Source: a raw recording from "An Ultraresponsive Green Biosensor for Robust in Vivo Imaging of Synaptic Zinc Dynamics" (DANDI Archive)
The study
Many cortical synapses release zinc with glutamate. The authors express hpGRISZ, a genetically encoded green sensor that brightens with extracellular (synaptic) zinc, by virus in neurons of mouse auditory cortex, and ask whether it can report sound-evoked zinc in vivo.

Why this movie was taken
It is one of several mice imaged before and after infusion of the extracellular zinc chelator ZX1 or, as a control, ACSF. This is a ZX1 mouse (MK0002, female C57BL/6J, P91), right auditory cortex, wide-field, 470 nm excitation. Top row: before ZX1, mean of 17 trials; bottom: after, mean of 15, begun 110 min after the top row's trials ended. Left: fluorescence, separate contrasts. Right: dF/F against the 1 s before the sound, shared contrast (mid-grey no change, white +0.6%, black -0.6%), smoothed, middle half of trials averaged at each pixel, dim pixels damped. Clip 0 to 8.4 s, 85 frames, about 0.1 s apart (two 20 Hz frames averaged). Broadband sound (6-64 kHz, 60 or 70 dB pooled) starts at 1.5 s in both rows; its duration is not given. No scale; the picture may be rotated or mirrored. Bleaching, movement, stray light and blood flow are uncorrected, so not every change need be zinc; single trials cannot be seen.

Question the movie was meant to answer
Does fluorescence change after the sound, where and when, and does it differ between before and after ZX1?

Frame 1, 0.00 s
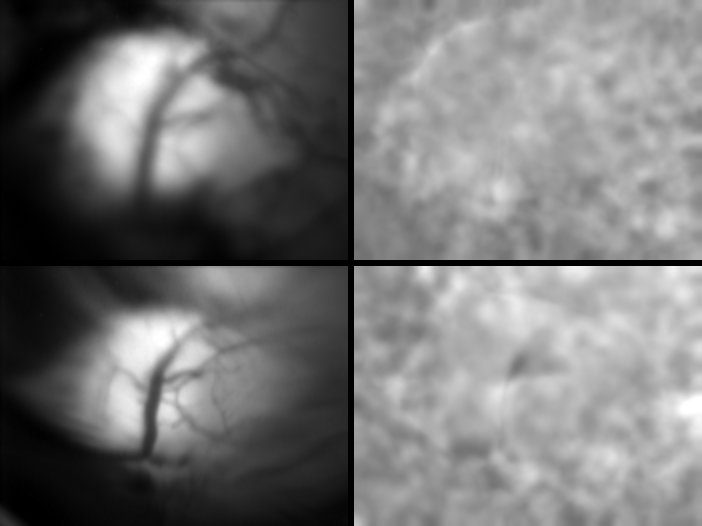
Neurons in this patch of auditory cortex carry hpGRISZ, a sensor that brightens when zinc binds it outside the cell. In many cortical glutamatergic neurons, the transporter ZnT3 loads zinc into synaptic vesicles, so firing can release it with glutamate; in the cleft it tunes transmission, for example by inhibiting NMDA receptors. Sound should drive thalamic input and then local cortical circuits, whose zinc-containing terminals could raise sensor fluorescence. ZX1 binds extracellular zinc, so a zinc-dependent rise should shrink after infusion, while signals from blood flow or intrinsic fluorescence need not.

Here the cortex is in its pre-sound state. Fluorescence is concentrated in one bright patch, probably reflecting where the virus was expressed, though illumination and optical access also shape it. A large surface vessel and its branches cross the patch as shadows because haemoglobin absorbs both excitation and emission light. The vessels are sharper after ZX1, so focus or optical clarity differs between sessions. Neither dF/F map shows an organised cortical response, only weak mottling. Both sessions start slightly above their later baseline, by about 0.2% before ZX1 and 0.3% after it, probably from bleaching, and the dark streak along the vessel after ZX1 suggests small movement or a blood-volume change. Resting brightness alone cannot reveal zinc levels.

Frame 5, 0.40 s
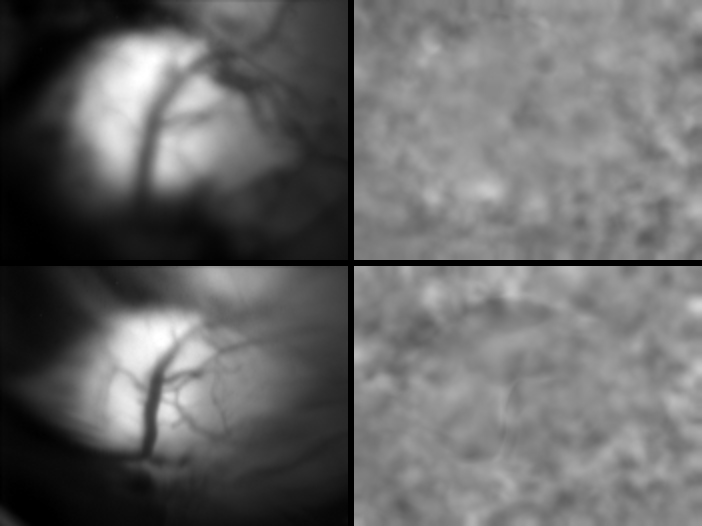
The auditory cortex is still waiting for the sound, and neither session shows an organised change in sensor fluorescence that could be read as zinc release. The faint overall lift, clearer after ZX1, settles toward mid-grey within 0.4 s. That fits early bleaching or lamp settling as the record approaches its own baseline second, though a slow drift in blood volume or ongoing activity is not excluded.

What does fluctuate follows anatomy. After ZX1, thin light and dark lines along the large vessel and the border of the bright patch come and go, and change sign, between successive frames. Paired edges like these suggest the brain shifting slightly, probably with breathing or heartbeat, while a change in vessel calibre could add to them. They stand out where sharp vessels meet bright tissue, so the better-focused later session should show them more. Later signals confined to these edges will be weak evidence for synaptic zinc.

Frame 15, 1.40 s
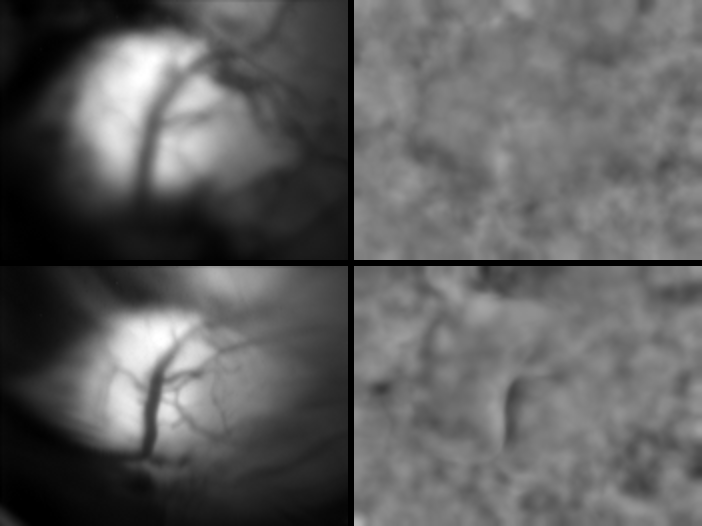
The auditory cortex is still unstimulated, with the sound due 0.1 s later, and neither session shows a broad rise in sensor fluorescence over the expressing tissue. Nearly all of this interval is the reference second, so the average is held near mid-grey by construction. Steady resting zinc would not show here; only departures from that average would.

The clearest departure, after ZX1, is mechanical. The large vessel is darker along one flank and lighter along the other at 0.7 s, almost disappears at 0.9 s, and shows the opposite pairing by 1.4 s. Dilation should darken both flanks, so this reversal favours the brain shifting sideways and back, probably with breathing or body movement. Heartbeat, which I offered earlier, is less likely, because a mouse's pulse is fast enough to be largely averaged out. This motion precedes the sound, so similar paired edges afterwards need not be evoked.

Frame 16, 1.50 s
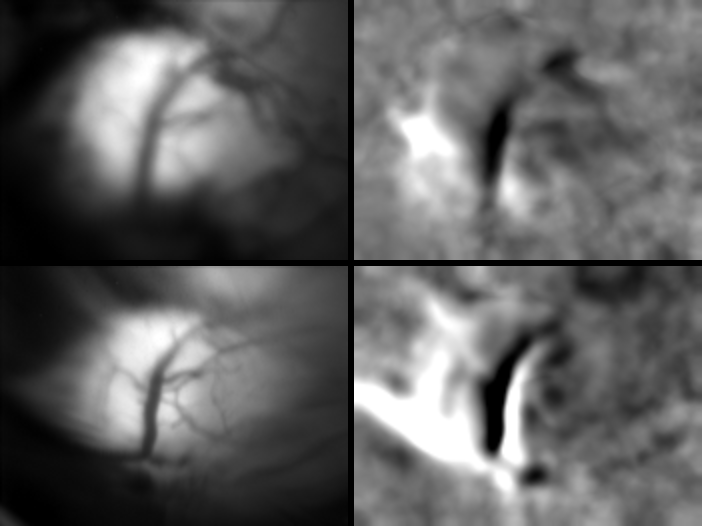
The sound has just begun, and the first thing the cortex shows is a jolt of the tissue, not a recognisable zinc signal. In both sessions the large vessel darkens along one flank and brightens along the other, while the border of the expressing patch on the darkened side brightens strongly. A shift of vessel and bright tissue toward that border would produce all three changes. Blood-flow responses usually take several hundred milliseconds, too slow for this.

I warned that paired edges after the sound need not be evoked. These are far larger than before it, share a direction in both sessions and survive averaging of the middle half of trials, so the movement is probably sound-locked, perhaps a startle; in other mice, sounds evoke startle-like body movements in under 50 ms (PMC9905016). The displacement itself is about twice as large after ZX1, beyond the effect of sharper edges, and says nothing about chelation.

Auditory input normally reaches cortex within tens of milliseconds, so terminals may already be releasing zinc, but the patch interior away from edges shows no broad rise; it dips by about 0.1% in both sessions.

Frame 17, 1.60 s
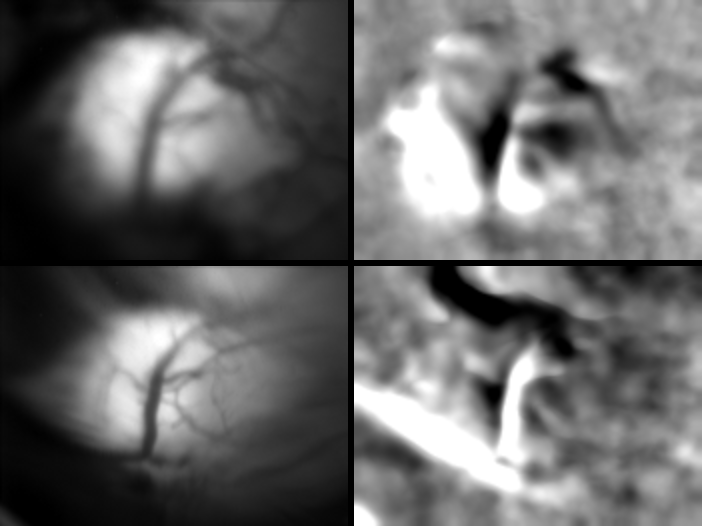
The jolt of the cortex is still developing, and before ZX1 it lights an area that could be mistaken for zinc release. The tissue has moved on in the same direction, to about twice its displacement at 1.5 s, and brightening spreads from the border ahead of it well into the expressing tissue on both sides of the large vessel. The shift alone would produce roughly 0.7% of the 0.9% rise beside that border. Expressing tissue of even brightness, where a shift changes little, stays at its pre-sound level. Evoked release from zinc-containing terminals could be this fast, so a small component is not excluded, but no separate zinc signal is visible.

After ZX1 no comparable broad rise appears inside the patch, yet the movement differs. The border near the trunk's outer end brightens while the opposite border darkens, so the jolt has turned to run partly along the trunk. The trunk keeps its light flank but has lost most of its dark one, so tilt or defocus may contribute. The lack of a broad rise therefore need not reflect chelation; different motion between sessions could mimic, or hide, an effect of ZX1.

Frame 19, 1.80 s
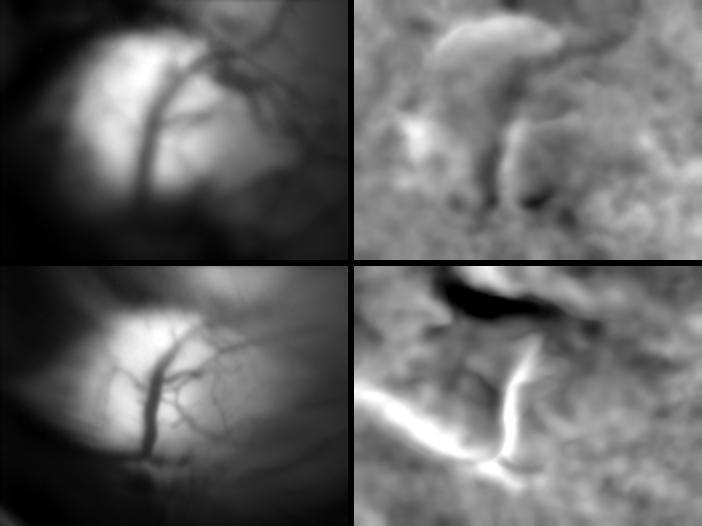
Before ZX1, the brain lurches most of the way back within about 0.1 s and the broad bright area collapses with it, leaving mainly a small bright spot near the patch border and a light flank along the large vessel. For this to be synaptic zinc, the zinc would have to be cleared and leave the sensor almost at once, so the returning tissue explains it more simply. At 1.7 s a faint lift of just under 0.1% also crosses the patch interior, but it is larger, 0.2% or more, in the dim tissue outside the patch and has left the interior by 1.8 s. It does not follow the brightest sensor expression, so it is poor evidence for zinc.

After ZX1, the brain returns more slowly. The bright and dark borders narrow but persist, as does the trunk's light flank, so the tissue probably remains displaced. Before ZX1, a faint crescent forms along the border near the trunk's inner end at 1.7 s and broadens by 1.8 s. A slight shift of the patch toward that end accounts for most of it, so it need not be a slower sensor response. Neither patch interior shows a clear broad rise at 1.8 s.

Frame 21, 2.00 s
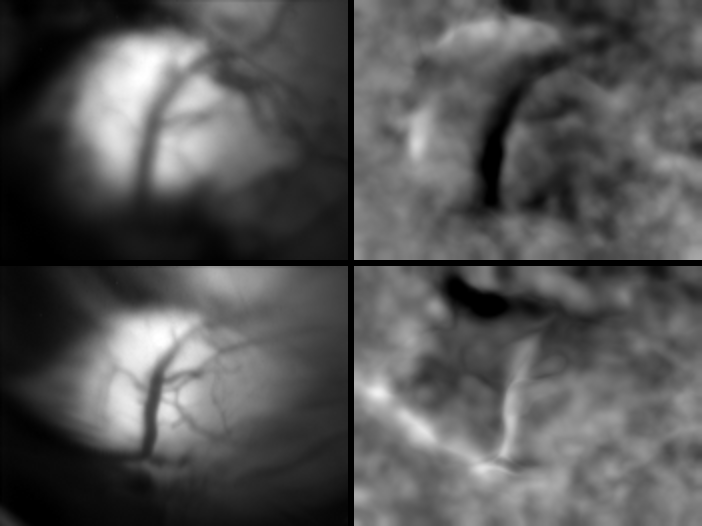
The expressing cortex begins to dim in both sessions, 0.4 to 0.5 s after sound onset. Away from vessels and borders, fluorescence falls to about 0.2% below baseline by 2.0 s, equally before and after ZX1. The timing is plausible for an early rise in blood volume after neural activity or arousal, with added haemoglobin absorbing light, though nothing here measures blood directly.

Before ZX1, the large vessel dims more than the tissue. Its light flank is gone by 1.9 s, and a continuous dark band then deepens along the trunk, with fainter darkening around a side branch. Without a light partner this no longer looks like simple displacement, so dilation or extra blood in the vessel probably contributes. The band sits toward one flank, however, and the patch border on that side keeps a bright streak, so a small sideways shift may add to it. The crescent at the inner-end border weakens without spreading inward, unlike a growing sensor response.

After ZX1, the brain keeps settling: both borders and the trunk's light flank fade together. The trunk shows no comparable darkening, though residual motion could mask it, and ZX1 need not be the cause. Blood could hide a small zinc rise in either session.

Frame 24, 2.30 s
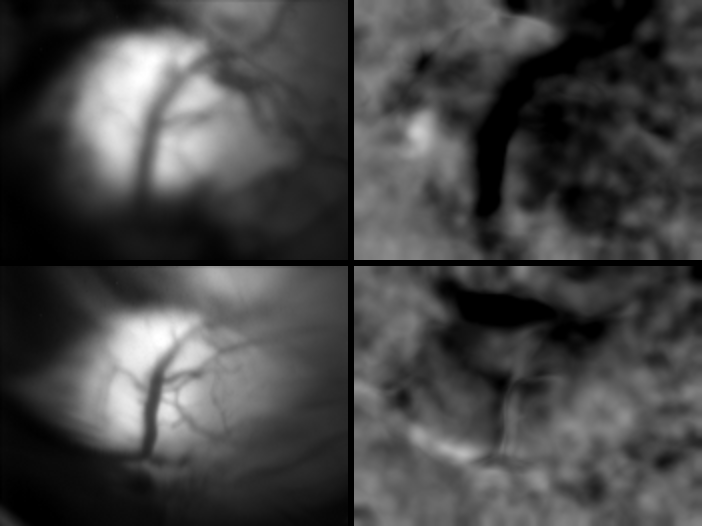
Dimming of the whole expressing cortex now dominates both sessions, 0.8 s after sound onset. Away from edges it doubles before ZX1, to about 0.4%, and reaches 0.34% after, and tissue outside the patch dims too. Added blood is the likely cause: stimulus-locked changes also occur in cortex expressing plain GFP, which senses nothing (PMC12119086).

The sessions differ in where it is deepest. Before ZX1, the large vessel loses about 0.9%, more than twice the tissue's loss, and its dark band spans most of the trunk and continues beyond its inner end. With no light flank, this fits dilation or added blood better than displacement. Tissue on the trunk's side-branch side also dims most. The inner-end crescent shrinks, so it was unlikely to be the start of a growing sensor response.

After ZX1, the trunk dims no more than its surroundings, and the side-branch side dims least. The trunk's light flank and the bright border fade, while the dark inner-end border enlarges after 2.1 s, as the patch shifts again toward the outer end and the general dimming adds to it. Neither interior brightens broadly, so a zinc rise could be hidden in both.

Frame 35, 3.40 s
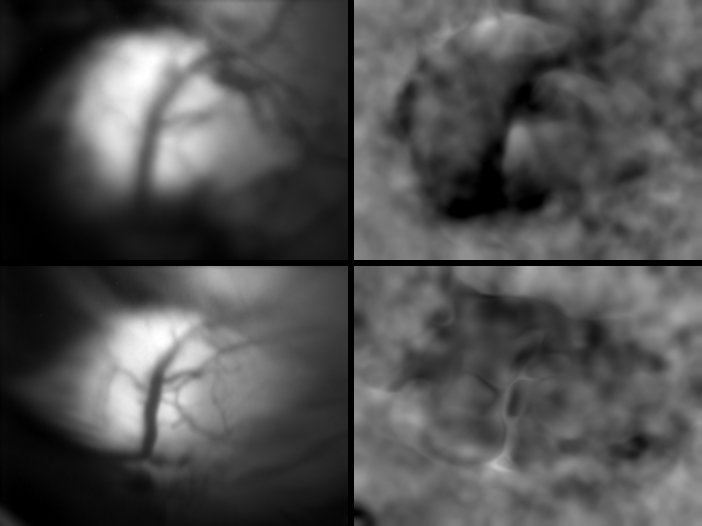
The cortical circulation probably passes its strongest sound-linked phase and starts to recover, with the same size and timing in both sessions. Expressing tissue away from edges is dimmest near 2.6 s before ZX1 and 2.7 s after, at about 0.45% below baseline in each, and has recovered to just under 0.3% by 3.4 s. Before ZX1, the trunk stays almost 1% below baseline until about 2.9 s, then halves by 3.4 s, while darkening around the side branches lightens, as expected if added blood drains away.

After ZX1, dimming covers the tissue between the trunk and the inner-end border first; the side-branch side, dimmed only half as much at 2.3 s, reaches about 0.4% by 2.8 s. The black inner-end border is not its source: residual displacement and the general dimming add up there. That border loses its dark band quickly between 3.2 and 3.4 s, too fast for blood alone.

Before ZX1, the outer-end border darkens from about 3.0 s, and by 3.4 s the opposite border has brightened and a light flank has appeared beside the trunk. That pairing suggests the tissue shifting toward the inner end rather than late zinc release. Neither interior brightens broadly, so a small zinc rise could still be hidden.

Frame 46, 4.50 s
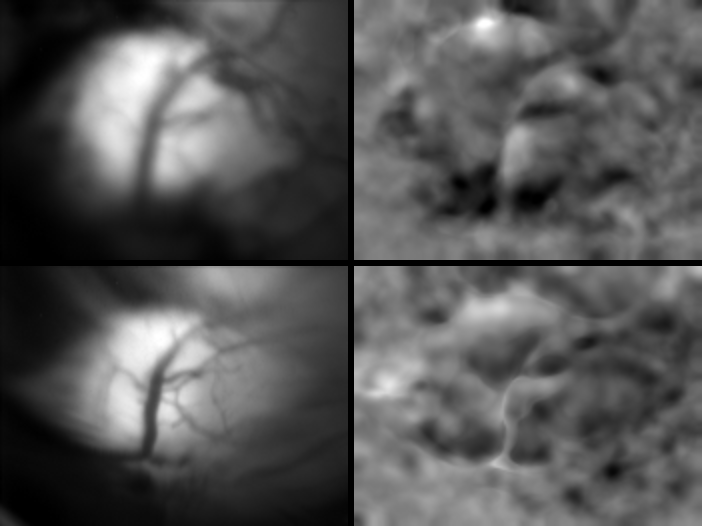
The cortical circulation keeps returning toward its pre-sound state, while the tissue continues to shift. Before ZX1, the trunk's dark band lingers until about 3.8 s, then mostly clears by 4.0 s, and the patch interior drifts back toward mid-grey, as expected if added blood drains. The outer-end border stays dark, though weakening, while the inner-end border brightens into a compact spot. With the trunk's light flank still present, this fits a sustained shift toward the inner end better than late zinc release.

After ZX1, the inner-end darkening fades by about 3.8 s as the outer-end border briefly brightens. Between 4.3 and 4.5 s the pattern reverses: the inner-end border brightens broadly and tissue beside the trunk's outer end darkens. This is probably another movement. The trunk itself becomes lighter along much of its length, perhaps from less blood or slight constriction, though displacement could contribute. Neither session shows a brightening that fills the expressing tissue.

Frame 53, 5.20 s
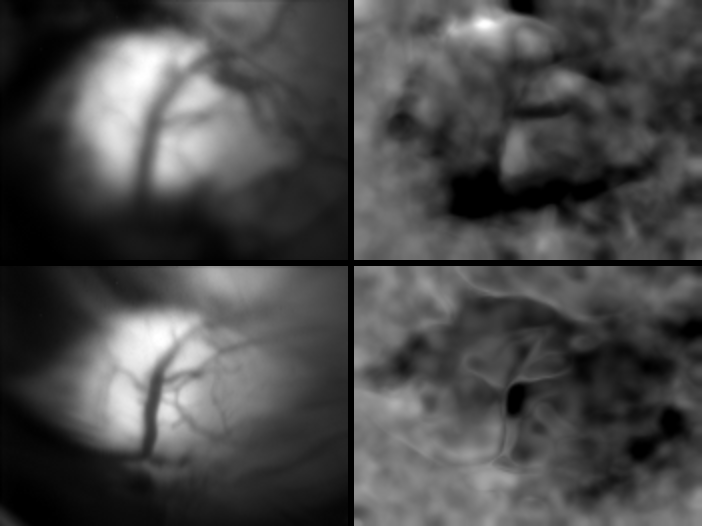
The expressing cortex dims a second time in both sessions, 3.7 s after sound onset, while its movement differs between them. From about 0.14% below baseline at 4.5 s, tissue away from edges falls to 0.28% by 5.2 s before and after ZX1 alike. Added blood is the likely cause, since the fall is broad and gradual, though defocus could contribute, especially after ZX1.

Before ZX1, the outer-end border stops recovering and, mostly between 5.1 and 5.2 s, darkens into a continuous band while the inner-end border stays bright. With the trunk's light flank still present, the tissue has probably shifted further toward the inner end.

After ZX1, the inner-end brightening holds until 4.8 s, is nearly gone by 5.0 s, and gives way to darkening by 5.2 s as the patch moves back past its starting point toward the outer end. The trunk's lightening goes with it, so it was more likely displacement than the constriction I suggested. A compact dark spot grows on the trunk's flank beside the side-branch junction, probably where the vessel now overlies bright tissue, though local blood could contribute. Zinc release should brighten hpGRISZ, and neither interior does so broadly.

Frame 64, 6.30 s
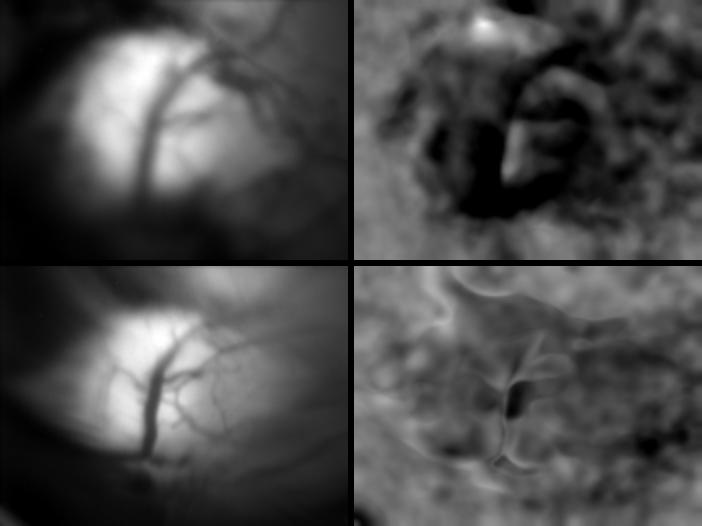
The auditory cortex shifts again before ZX1, and the second dimming runs on different schedules in the two sessions. Before ZX1, a dark band grows from about 5.4 s along one flank of the trunk and continues past its inner end, strongest near 5.9 s, when the shift toward the inner end also peaks. The opposite flank brightens with it, so the vessel has probably moved; its wide reach and the dark side branch also allow extra blood. By 6.3 s much of this shift has reversed and the band beyond the inner end thins, yet tissue on both sides of the trunk has dimmed to about 0.4% below baseline. Added blood volume or defocus explains that better than displacement.

After ZX1, the dimming is deepest near 5.4 s, at 0.36%, and has recovered to about 0.24% by 6.3 s. The inner-end border darkens abruptly at 5.4 s, then recovers by about 6.1 s. The spot beside the branch junction switches to the trunk's other flank at 5.6 s, then returns. That favours displacement over the local blood I allowed earlier.

Neither interior brightens broadly, and dimming is opposite to a zinc-driven rise in hpGRISZ, though it could mask a small one.

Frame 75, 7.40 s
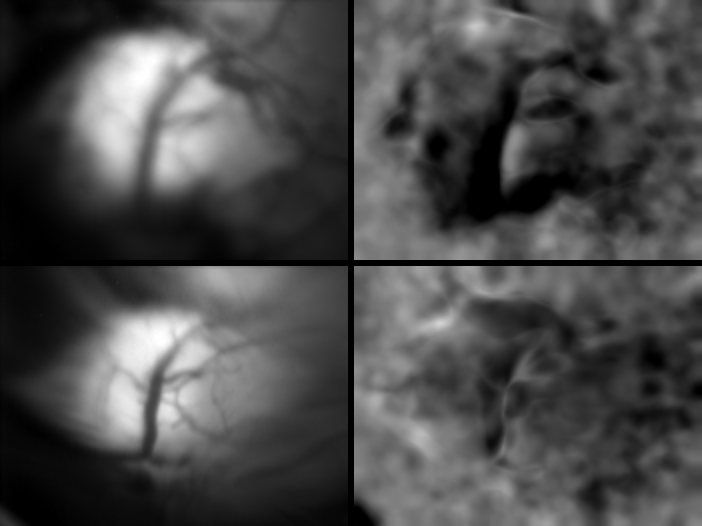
Before ZX1, the dimming of the expressing tissue passes its second low point but only partly lifts, and the cortex stays displaced. Tissue away from edges is darkest around 6.5 s, at about 0.4% below baseline, and still about 0.3% below at 7.4 s. The trunk's dark and light flanks and the dark outer-end border remain, with the patch still shifted toward the inner end by about the same amount as at 6.3 s, so two processes probably overlap: a sustained shift, and a slower change in blood volume or focus. The inner-end bright spot fades because the shift there is modest and the general dimming offsets it. A dark patch lingers at the side branch, where extra blood or displacement could contribute.

After ZX1, the expressing tissue dims again as a whole, from about 0.24% to 0.32% below baseline, and darkens more near the inner-end border from about 6.8 s. The spot beside the branch junction lasts until 7.3 s, then mostly vanishes by 7.4 s as darkening appears on the trunk's opposite flank toward its outer end, again favouring movement.

The pre-ZX1 lightening is recovery toward baseline, and neither interior rises above it, so these late changes give no evidence of zinc release.

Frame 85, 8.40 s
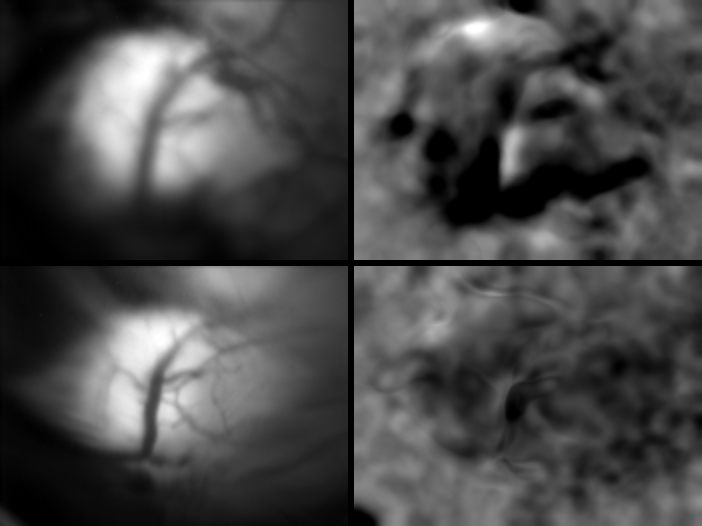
The cortex ends the record still dim in both sessions, and before ZX1 still displaced. There the inner-end bright spot strengthens from 7.6 s and widens along that border as the outer-end band broadens, so the shift toward the inner end roughly doubles by 8.4 s. The trunk's dark flank retreats from its inner half, perhaps as added blood drains or the sideways shift eases, but expressing tissue away from edges recovers little and stays nearly 0.3% below baseline; the side-branch side remains about 0.5% below.

After ZX1, the tissue dims further, to 0.43% below baseline at 8.0 s, almost as deep as its first sound-linked dip, and is 0.36% below at the end. Because it deepens and then partly lifts, bleaching alone cannot explain it; blood volume or defocus probably contributes. The dark spot beside the branch junction reappears by 7.6 s, and the inner-end border darkens most around 7.9 to 8.2 s. Both weaken by 8.4 s, the border too fast for blood drainage alone and more like movement.

Neither interior shows a sustained, broad rise 6.9 s after sound onset. Fluorescence changes after sound in both sessions, but movement and probable blood flow dominate; a ZX1-sensitive zinc signal is neither demonstrated nor excluded.

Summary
In auditory cortex, sound-driven firing can release vesicular zinc, which would brighten hpGRISZ on expressing neurons. Haemoglobin absorbs the same light, and tissue movement shifts vessels and patch borders, so the three can overlap.

Before the sound, both sessions showed only weak drift and small movements. At 1.5 s the tissue jolted in both, about twice as far after ZX1. Before ZX1, a broader rise at 1.6 s, mostly explained by the shift, collapsed as the tissue returned. From about 1.9 s the whole expressing patch dimmed in both sessions, to the same depth (about 0.45%) near 2.6 to 2.7 s, then recovered to about 0.1% by 4.0 to 4.5 s, probably as blood was added and drained. Only before ZX1 did the large vessel dim further, to nearly 1%.

A second dimming followed, deepest near 6.5 s before ZX1 and 5.4 s after, and the later session dimmed again near 8.0 s. Before ZX1 the tissue stayed displaced through 8.4 s; after ZX1 it shifted back and forth. Neither patch interior showed a sustained, broad brightening.

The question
The movie answers partly. Fluorescence changes after the sound in both sessions: immediately at vessel flanks and borders (1.5 s), then as patch-wide dimming (2.3 s), then as a second dimming with uneven border changes (5.2 and 8.4 s). The first dimming matches in size and timing before and after ZX1; the sessions differ in the extent and path of movement, in the vessel's extra darkening, and in when later dips come. The broad rise at 1.6 s before ZX1 was mostly displacement, and a faint lift at 1.7 s was stronger outside the patch. Four other mice of the study, two ZX1 and two ACSF, show what was missing here: before infusion, a compact rise of 0.5 to 1.2% starting about 0.2 s after the sound and lasting roughly 1 s. At the same site it was weaker afterwards in all four, including both ACSF controls, so even a loss would not by itself prove chelation. A ZX1-sensitive zinc signal is neither shown nor excluded in this mouse.

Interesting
1. The cortex jolts within about 0.1 s of sound onset in both sessions, far more than in the four other mice. This may be an acoustic startle or other body reflex moving the brain; sounds evoke startle-like movements in under 50 ms in other mice (PMC9905016). I am confident of movement, less of startle. Filming face and body, varying loudness and registering single trials would test it.

2. Patch-wide dimming is equal in the two sessions, yet the large vessel darkens further only before ZX1. Tissue blood volume may respond alike while the surface vessel's share changes with arousal, session time, infusion or perhaps zinc signalling. I am moderately sure blood contributes and unsure why the vessel differs. Simultaneous haemoglobin-reflectance imaging with ACSF controls would separate these.

3. Both sessions dim a second time, beginning about 3 s after sound onset, at different paces. A slow vascular oscillation or a later change in posture or arousal could cause it. Confidence is low. Pupil, breathing and locomotion records, silent trials and a zinc-insensitive sensor would help.

